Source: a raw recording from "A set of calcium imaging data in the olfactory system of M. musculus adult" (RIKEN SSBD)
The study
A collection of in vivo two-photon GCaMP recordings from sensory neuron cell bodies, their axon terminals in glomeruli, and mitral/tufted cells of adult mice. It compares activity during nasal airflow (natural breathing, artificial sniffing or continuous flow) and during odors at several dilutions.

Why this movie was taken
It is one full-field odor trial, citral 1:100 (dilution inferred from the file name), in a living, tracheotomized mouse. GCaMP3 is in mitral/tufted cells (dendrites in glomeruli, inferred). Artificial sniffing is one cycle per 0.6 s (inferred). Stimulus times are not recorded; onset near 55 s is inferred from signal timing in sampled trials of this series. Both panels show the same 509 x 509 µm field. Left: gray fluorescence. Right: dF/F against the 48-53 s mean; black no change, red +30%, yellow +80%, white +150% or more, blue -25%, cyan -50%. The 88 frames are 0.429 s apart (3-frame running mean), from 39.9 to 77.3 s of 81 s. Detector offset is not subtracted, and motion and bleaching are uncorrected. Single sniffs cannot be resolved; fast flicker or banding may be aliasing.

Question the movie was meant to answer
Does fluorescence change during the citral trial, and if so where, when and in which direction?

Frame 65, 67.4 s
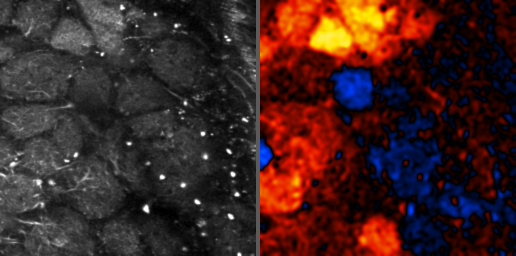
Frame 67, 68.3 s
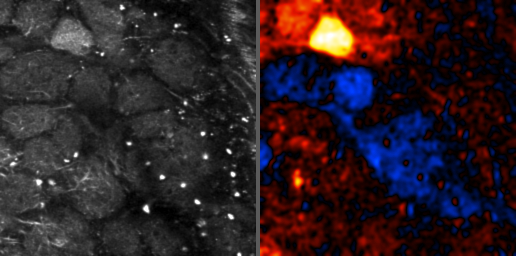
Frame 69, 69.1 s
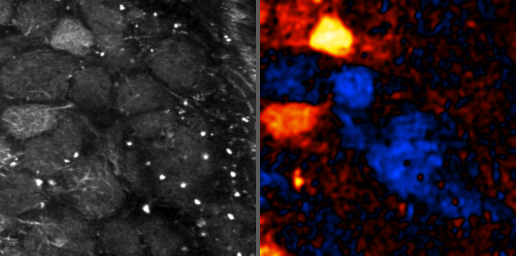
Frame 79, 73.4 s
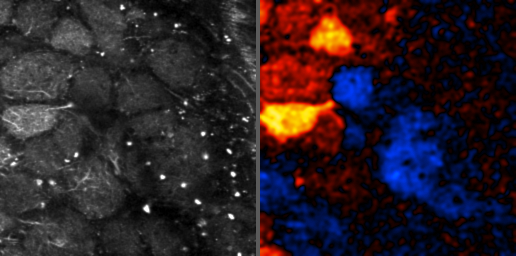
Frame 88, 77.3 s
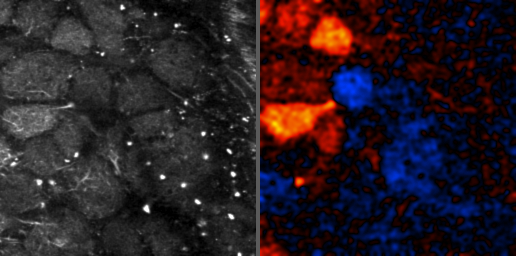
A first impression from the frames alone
Off-responses begin one glomerulus after another over several seconds. Seen: after the shared fall at 67.4 s, the compact top-edge glomerulus climbs to about 130% by 68.3 s. The corner one climbs to about 55% by 69.1 s and the one below the oval to 70-80% by 71-72 s. The oval follows at about 20% by 73.4 s and the wedge at about 20% by 77.3 s. Each rise stops at a territorial border. The earlier notes say the three main off-responses repeat in two other citral trials. Inference: each glomerulus may pass its own effective concentration as residual citral clears, or may escape receptor depolarization block or inhibition at its own time. If so, the order at offset encodes a decaying concentration, complementing latency coding at onset. Off-responses as such are known; a reproducible multi-second order within one field deserves testing.

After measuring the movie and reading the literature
After citral stops, glomeruli rebound in repeatable order
When a citral smell of about 12 seconds ends, four spots in one mouse's smell center brighten again, two almost at once, one after about 1.5 seconds and one after about 2.8 seconds, in all three trials; the cause was not tested.

No blank, dilution series, odor or airflow trace, or receptor-terminal movie was available, so the cause of what follows is untested. All three trials share one field, presumably one mouse, with one odor and dose.

Citral drives many olfactory bulb glomeruli from about 55 to 67 s. When it ends, most fall to baseline within about 1.5 s. Four on the left of the field brighten again. Measured from the shared fall, half-rise comes at 0.1-0.2 s in the compact top glomerulus, 0.3-0.7 s in the corner one, about 1.5 s in the one below the oval and about 2.8 s in the oval. The color panel gives the same to about 0.15 s, though changing the bright-pixel clip moves one by 0.2 s.

The three-step order, early pair then below then oval, holds in 3 of 3 trials, under every calcium-decay correction and scan direction tried, and in ROI quadrants. Delays change at glomerular borders. Motion is at most half a pixel. The supplied 3-frame mean and line scan each blur by up to 0.43 s, too little for the later steps.

Several results narrow the claim. Compact and corner cannot be ordered safely: the order drops to 2 of 3 if lines scan upward. Separate starting times are not shown: slow rises from one common start, hidden by a decline, fit only modestly worse. Decay correction shrinks the oval-below gap to 0.3 s in one case. The wedge is too noisy to keep. Compact boosts an existing response, and the oval is weak, about 16% on the color panel in the main movie. A first simulation showed that a flat noisy trace can yield a median half-rise near 2.9 s; the real oval differs by its trough, absent in 0 of 2000 runs reaching -8%, and by its repeatability.

The likeliest account is recovery at a pace fixed for each glomerulus, from inhibition or receptor block. The reader's further step, that falling concentration sets the order, has thin support: onset order is reversed in three glomeruli, 3 of 3 trials, but partly below frame time, and glomeruli without rebounds have similar onsets and sag. The corner glomerulus hardly responds to odor at all.

The probable source paper, Iwata 2017, could not be opened and may plot this. The nearest paper opened, PMC3578271, reports OFF responses in juxtaglomerular neurons; PMC6397952 reports mitral/tufted responses to falling concentration. What remains new, within ten searches, is the repeatable order of half-rise among four output glomeruli: a modest new example of a known kind.

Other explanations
1. Fixed circuit or receptor kinetics without a role for residual odor, about 50%. For: corner rises with little on-response; a common start with different speeds fits nearly as well. Against: no measurement separates it from washout.

2. Masking by the calcium tail. It does hide start times, and it narrows the gaps, but the order early pair < below < oval stays in 3 of 3 trials at every decay correction tried. As sole cause about 8%. My first null simulation gave a median oval half-rise of 2.87 s from a flat trace (95th percentile limit 6.9 s), so the half-rise number alone can mislead. But that null never reproduces the real oval trough below -8% (0 of 2000 runs), and real values repeat within 0.05 s.

3. A stereotyped valve, airflow or second odor event after offset, driving different kinetics, about 10%. No flow trace; not excluded.

4. Motion, focus, bleaching, averaging, scan skew, aliasing: under 3% for the three-step order. The 3-frame mean blurs by +/-0.43 s and skew is at most 0.43 s, so they can make or unmake compact-before-corner, not below-before-oval.

5. Bleed from a neighbor: likely for the wedge; unlikely for the four, whose quadrants agree.

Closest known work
PMC3578271 (opened, passages read): nearest. Juxtaglomerular neurons in mouse olfactory bulb with calcium OFF responses; their latency follows stimulus duration, so they are locked to offset. Same: offset-locked rise in the glomerular layer. Differs: juxtaglomerular cells and short pulses; no ordered delays among glomeruli in the passages read. Left as new: a repeatable half-rise order over up to 2.8 s among four mitral/tufted glomeruli.

PMC6397952 (opened, passages): some mitral/tufted cells respond to falls in concentration. Differs: single units, one-sniff timescale.

PMC3610170 (opened, passages): M/T glomerular imaging; apparent offset responses in awake mice can come from sniff bursts. Differs: artificial sniffing here (inferred) makes that less likely.

PMC8059884 (opened, passages): glutamate signals on M/T dendrites have reproducible, glomerulus-specific time courses, some outlasting odor. Differs: no off-sequence in the passages read.

PMC5960692 (opened, passages): odor-specific post-stimulus responses in Drosophila.

PMC8127944 (opened, passages): M/T plume tracking; excludes offset periods. PMC5890244 (opened, passages): first sniff only. PMC11908152, PMC4219419, PMC7335155 (opened, word searches found nothing on offset or rebound; this does not show absence). PMC4672005: abstract opening only.

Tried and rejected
First-onset times from subtracting a scaled shared decay: false early onsets in topbig and topleft. Five-member sequence: wedge unstable. Strict compact-before-corner: depends on scan direction, 2 of 3 in one case. Claim of separate start times: common-start fit only modestly worse. Peak/steady ratio as predictor of off delay: mid-left, brightLL and botR have ratios of 1.9-3.0 and little or no off-response. Spatial wave: not supported by the map. First common-start simulation: poor null for the oval, replaced by a trough test.

